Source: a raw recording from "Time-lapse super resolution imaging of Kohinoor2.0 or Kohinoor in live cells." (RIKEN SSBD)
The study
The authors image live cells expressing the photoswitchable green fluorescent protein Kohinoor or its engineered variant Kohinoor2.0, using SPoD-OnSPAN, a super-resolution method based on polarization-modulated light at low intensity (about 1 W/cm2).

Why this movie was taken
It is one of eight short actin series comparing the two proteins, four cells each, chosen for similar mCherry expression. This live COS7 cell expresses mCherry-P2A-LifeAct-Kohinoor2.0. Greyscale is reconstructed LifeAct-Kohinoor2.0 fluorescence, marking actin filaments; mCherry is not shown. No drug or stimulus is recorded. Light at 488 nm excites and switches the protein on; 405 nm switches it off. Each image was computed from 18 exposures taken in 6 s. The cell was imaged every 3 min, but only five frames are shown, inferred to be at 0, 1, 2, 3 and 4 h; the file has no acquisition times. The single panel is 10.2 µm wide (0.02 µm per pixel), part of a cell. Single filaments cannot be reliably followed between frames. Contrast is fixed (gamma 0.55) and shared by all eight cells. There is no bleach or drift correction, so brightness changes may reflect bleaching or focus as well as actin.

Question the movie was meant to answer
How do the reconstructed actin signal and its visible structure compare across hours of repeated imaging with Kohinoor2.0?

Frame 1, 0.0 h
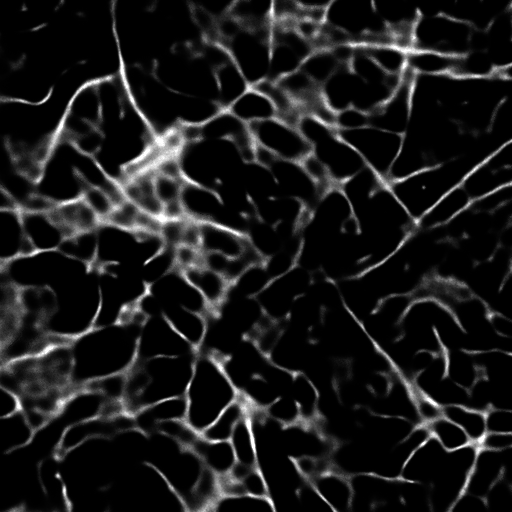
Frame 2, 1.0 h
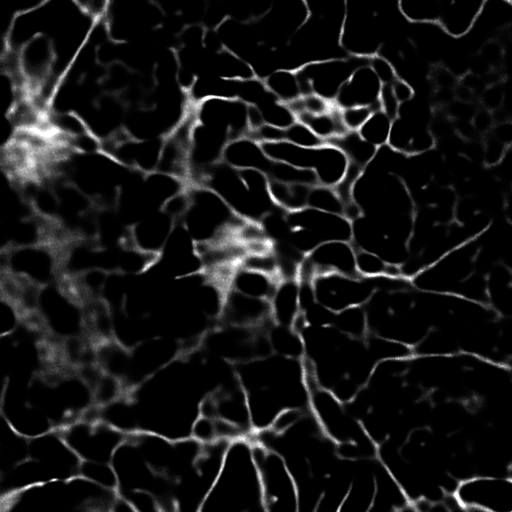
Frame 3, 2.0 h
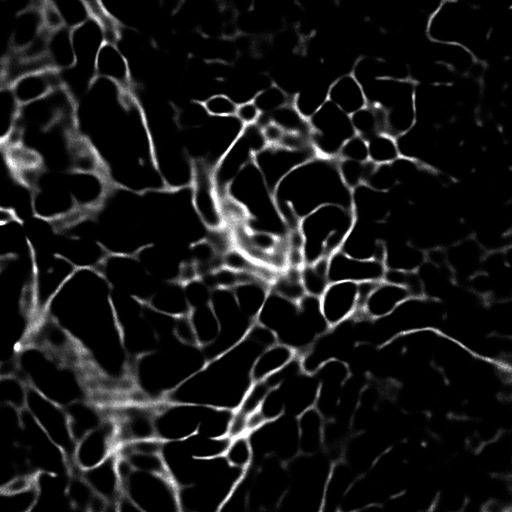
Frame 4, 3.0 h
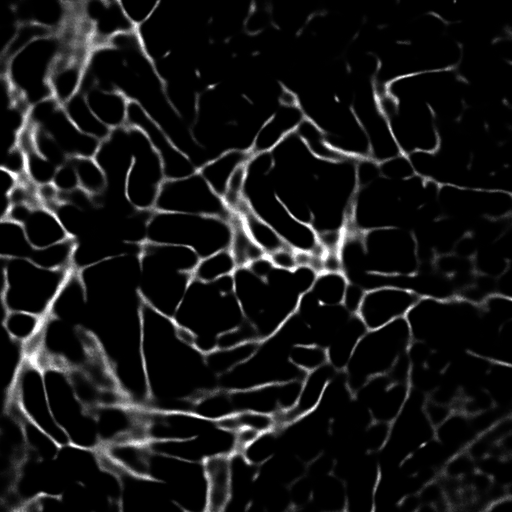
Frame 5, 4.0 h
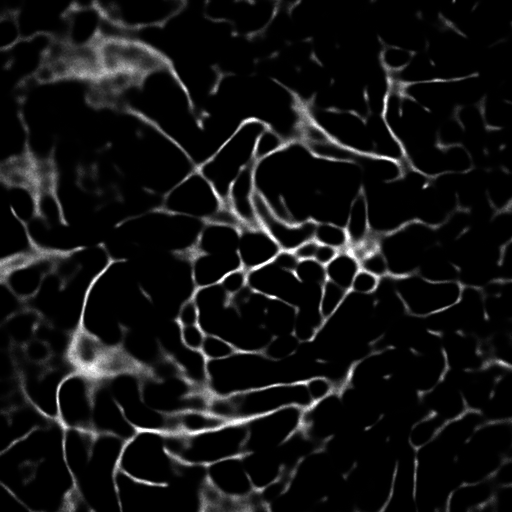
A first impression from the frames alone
Graded displacement of the web toward the sparse side around a nearly fixed crossing. Frames: between 3 and 4 h the dense-side bundle and node have a look-alike about 1 µm nearer the centre. By eye, the bright end of the central mesh chain and the end of the lower parallel strands lie a few tenths to about half a micrometre farther the same way, while an X-shaped crossing beside the central band stays almost in place. Rigid drift cannot give this gradient. A compact bright spot near the same dense-side site at 2 h may be an earlier position of the node. Inference: the web is pulled or flows inward as a deforming sheet, pinned at one membrane or adhesion anchor, probably with myosin II. Chance look-alikes are the main risk.

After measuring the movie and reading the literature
One part of an actin web slides sideways
In one cell of six examined, between two images inferred to be an hour apart, the lower part of the visible actin web probably shifted sideways by about 0.8 micrometre while the upper part barely moved; what moved it cannot be told from this movie.

The decisive test, following junctions through the omitted 3-min frames, cannot be run, so this rests on two images of one cell. The first reader saw the actin web move unequally between 3 and 4 h. That is probably right; the direction in which the movement varies is not, and the cause is untested.

The lower part of the web matches the next image best after a shift of 0.80 um, the upper part after 0.08 um. None of 45 images of other cells, and none of 8 mirrored images of the same cell, matches as well. Overlays show it directly: one shift aligns the crossing and upper strands, another the left bundle and part of the central ring. The shift changes over a micrometre or two from top to bottom. At the same height, the dense side and centre moved equally, so the proposed gradient toward the sparse side is not supported.

Several results count against a firm conclusion. Independent columns agree well in one lower band, but I chose its limits after looking; in the preset band vertical shifts scatter. In a scan of all heights strict agreement appears only in the upper part, and in reverse matching the lower columns disagree, although most lower medians still give 0.64-0.88 um. A uniform shift with heavy remodelling produced a comparable difference in 11 of 50 simulations, with either band. Adding agreement in both bands, none of 100 rigid simulations passed, against 24 of 100 sheared ones. The left node and the crossing are not convincing individually. I therefore put the shear at about 75%.

It was seen in 1 of 6 cells and 1 interval. None of the other 24 consecutive pairs shows it, but the test misses most simulated shears. One sister cell keeps its pattern and moves nearly uniformly, which argues against a fixed distortion. Hourly excerpting is the main way the movie could mislead; reconstruction and focus may add to it. Uncorrected drift means only relative motion is known.

If real, part of the web's layout outlasted an interval inferred to be an hour while it deformed. Anchoring and myosin II pulling remain inference; migration, movement of the nucleus, or sheets at different heights could do the same.

The source paper, PMC8350982, uses these series to compare clarity and brightness and describes no displacement in the passages read. The nearest study opened, PMC7877910, shows myosin pulses reorganizing ventral cortex into bundles; PMC5708734 shows moving meshwork nodes over seconds. What is left is one modest case of a known kind.

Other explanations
1) Uniform shift or drift plus patchy remodelling, with chance matches in the lower band: about 20%. For: 11 of 50 simulations at 30-40% survival reach the difference; lower band fails in reverse. Against: 0 of 100 also give agreement in both bands; whole lower band exceeds 45 of 45 null images.
2) Complete turnover with look-alikes throughout: about 3%. For: single nodes do not beat the null. Against: a check.
3) Reconstruction, tiling or optical distortion: about 2%. Against: gradual profile and no row jump; other3 has near-uniform shifts.
If the shear is real, its cause is open: myosin II contraction against an anchor; migration, spreading or nucleus/organelle movement dragging part of the web; sheets at different heights; or selective growth and loss. None was tested, so none is ranked.

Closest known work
PMC7877910, opened in part, nearest: U2OS ventral cortex reorganized by myosin IIA pulses into cortical stress fibres. Same: movement and reorganization of a ventral actin meshwork. Differs: bundle assembly, 30 s imaging, markers. Left as new: only a coherent relative displacement within a partly retained web over about an hour, in one COS7 cell.
PMC5708734, opened in part: NRK actin clusters acting as meshwork nodes move on or along it, myosin II-dependently, over seconds to tens of seconds. Differs: individual clusters, no displacement field.
PMC5316839, opened in part: HeLa actin vortices, stars and asters during adhesion, mainly Arp2/3-driven rather than myosin-driven. Differs: pattern types, no shear.
PMC8350982, opened in part: the source; no displacement analysis in passages read.
PMC10733299, search abstract only: F-actin constantly moves over adhesions, talin clutch.

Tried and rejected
Single-patch matching as proof: about 22% pass the 95% null. Rigid rotation: little better than translation. Same shear at 2-3 h: not found. Left/right gradient: not found. Tiling jump: not seen. Column agreement as strong evidence: weakened, because it depends on band limits, fails in reverse and is insensitive. A check's null: too small and coarser than the real search, redone in a check. Affine terms of other movies: not interpreted, because affine fitting also raises null scores. Could not be run: intermediate frames, markers, inhibitors. Two of the eight movies were not opened.
Could processing cause it? Each image is computed from 18 exposures over 6 s; motion within 6 s cannot easily give a displacement between images an hour apart, and no row jump was seen, but raw exposures were not available. Reconstruction sharpens weak structure and could alter which strands appear. Excerpting to one image per hour is the main danger: turnover between frames can create false correspondences. Focus change and missing drift correction are also possible; uniform drift alone cannot make the two parts move differently.

